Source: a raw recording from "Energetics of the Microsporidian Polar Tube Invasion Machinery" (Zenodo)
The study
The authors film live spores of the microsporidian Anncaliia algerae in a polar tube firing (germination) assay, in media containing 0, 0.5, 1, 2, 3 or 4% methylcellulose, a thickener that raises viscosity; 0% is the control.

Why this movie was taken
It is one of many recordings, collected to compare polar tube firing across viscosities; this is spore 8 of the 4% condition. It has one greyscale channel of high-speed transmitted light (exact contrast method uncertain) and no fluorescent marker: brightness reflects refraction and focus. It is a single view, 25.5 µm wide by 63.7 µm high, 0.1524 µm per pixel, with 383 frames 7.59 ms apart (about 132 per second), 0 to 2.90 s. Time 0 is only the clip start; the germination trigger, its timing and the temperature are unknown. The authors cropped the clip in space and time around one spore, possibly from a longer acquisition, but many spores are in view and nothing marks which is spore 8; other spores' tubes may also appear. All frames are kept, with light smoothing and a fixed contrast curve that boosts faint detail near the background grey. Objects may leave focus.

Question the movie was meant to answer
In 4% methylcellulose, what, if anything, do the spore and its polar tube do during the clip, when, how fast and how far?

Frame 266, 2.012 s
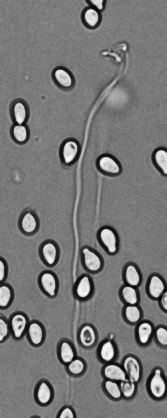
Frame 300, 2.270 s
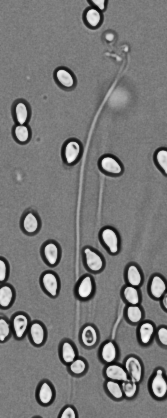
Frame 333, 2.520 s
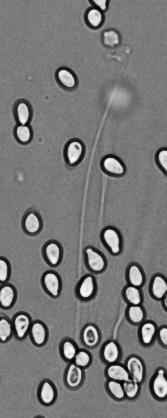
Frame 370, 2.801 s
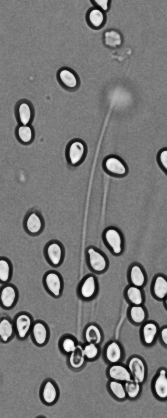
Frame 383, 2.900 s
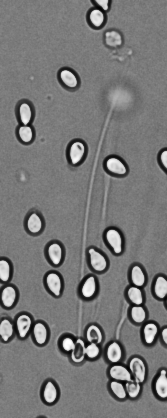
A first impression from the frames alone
Discharge switches the tube to a straight, tensioned, shortening cable that hauls the spent spore. Seen: shaft bends that had persisted for over 1.5 s smooth out within roughly 0.1 s as the sporoplasm emerges. The spent spore then travels nearly 7 µm along the tube by 2.520 s, while the tangle moves back only about 0.3 µm. Known: tube shortening after sporoplasm release is reported for this species. Inference: cargo or pressure may hold the tube extended, and its loss would let an elastic wall recoil. The unusual feature is the tight timing between emptying, straightening and the onset of traction, which points to one mechanical trigger. In a host this could draw the spore toward the delivery site. Slack hidden in depth remains an alternative.

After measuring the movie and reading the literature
Emptying tube straightens, shortens and drags its spore
In one recorded firing of a microsporidian parasite, as the cell contents left the far end of the injection tube, the tube's bends pulled out, the tube became about an eighth shorter in the image within a third of a second, and the emptied spore was dragged several micrometres along it; dragging was seen in 2 of 4 such firings.

Two tests that the mechanism needs, tube length in depth and marks along the wall, cannot be run on these movies, so elastic recoil remains an inference.

A microsporidian infects by firing a long thin tube and squeezing its cell body through it. In the main movie the first tube stands extended with stable bends for well over a second. At about 2.19 s the sporoplasm begins to swell at the tip. From then the bends disappear: mid-shaft bend amplitude, steady at 0.127 um with a spread of 0.001 um, falls to 0.014 um by 2.29 s. The shaft loses about half its contrast while neighbouring spores keep theirs, which fits emptying rather than refocus. The spore creeps about 0.36 um during straightening, then travels quickly, at up to about 85 um/s, reaching about 6.4 um by 2.52 s and, less certainly, 9.6 um by 2.86 s. The tangle moves about 0.3 um by 2.52 s, at a mediocre match.

The guided trace loses about 7.3 um by 2.52 s, of which in-plane bends supply about 0.9 um. The exposed tube is thus about 13% shorter in projection, later about 20%. A single projection could exaggerate this if slack lay in depth; tube sliding into the spore is also possible. Stage drift could not produce it.

The observation is confirmed for this event. The interpretation is partly supported: the spore is drawn along a straightened, shortening tube, but the changes are staged over about 0.1 s and nothing shows one trigger.

Other movies narrow the claim. Among 4 discharges, the spore is hauled in 2. The second, also in 4% methylcellulose, moves about 2.7 um as its droplet fills; its file appears to have frames out of order and refocusing, so neither speed nor straightening is usable. In the other 2 the spore stays fixed: bends fall by about a quarter in one, and hardly in the 0% control, where the tip hook collapses instead. Complete straightening, and straightening before hauling, are therefore 1 of 4. A tube without discharge was also nearly straight.

The kind of event is known. Jaroenlak 2020 states that wave amplitude falls as cargo emerges in this species, citing Frixione 1992, and that tubes shorten afterwards, by 3% on average in A. algerae. A contracting wall has been proposed in V. necatrix. The source paper's searched text does not report it. What remains as new is the size of shortening and the order in one event, and spore hauling in two.

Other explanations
1) Slack or tilt hidden in depth, so that projection exaggerates shortening. For: single view; lower shaft defocused. Against: visible bends hold only about 0.9 of about 7.3 um, so depth bends would need to be several times larger. Not excluded; about 0.15.
2) Tube withdrawn into, or sliding through, the spore. For: no wall marks. Against: Jaroenlak 2020 describes distributed shortening, but in E. hellem. About 0.15.
3) Tube fed forward into the terminal tangle. Against: tangle arms do not visibly grow, but they fade, so this is weak evidence. About 0.05.
4) Stage drift, flow or refocus. Against: up to about 0.4 um drift error against 6.4 um travel; neighbours keep their contrast; motion follows the tube. <0.03.
5) Spore moved by expulsion flow rather than by the tube. Against: most travel comes after the droplet is near full size; but the droplet still grows about 12% from frame 310 to 350, so residual flow is not excluded. About 0.05.
6) Bends relaxing passively, unrelated to discharge. Against in the main movie: flat for 19 frames, then a 9-fold drop in 0.1 s. For: bends also decline slowly before discharge in 4% spore 2 (excess 0.75 to 0.55 um, frames 45-150). <0.05 for the main event.

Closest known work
Nearest: PMC7526891 (Jaroenlak 2020, same species; opened by passage). It says that as cargo emerges the amplitude of the waveform is reduced, as noted by Frixione 1992, and gives tube shortening 3 s after ejection of 3% in A. algerae, 24% in E. hellem and 5% in E. intestinalis. Same: straightening at cargo emergence, shortening afterwards. Left as new: spore hauling (2 of 4 discharges here), and in 1 event about 13-20% projected shortening within 0.7 s and the order at 7.6 ms resolution.
PMC10931468 (opened by passage): V. necatrix tube shortens after cargo emergence; wall layer proposed to stretch and contract. Same proposed mechanism, other species.
PMC10468886 (review, opened by passage): tube rapidly shortens once sporoplasm is released.
PMC10381864 (review, opened by passage): only a citation of Frixione.
Frixione 1992: not openly available, not read; it could already describe hauling.

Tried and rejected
Unconstrained shortest-path and first ridge traces jumped to spore halos or the image edge; the first traces even gave no fall in bend over the long window because of this. Replaced by a visible mid-shaft window and a guided trace. A snap-like detachment of spore 6 was rejected when frames appeared out of order. Droplet area before frame 299 is unusable (threshold catches the tangle). Spore 6 shaft measures were discarded (refocus, spore in window). One outlier frame in spore 2 (120, rms 0.23) is a probable trace error. Spore brightness as an emptying clock was uninformative. Searches in checks found no paper describing spore hauling; title and abstract search only.

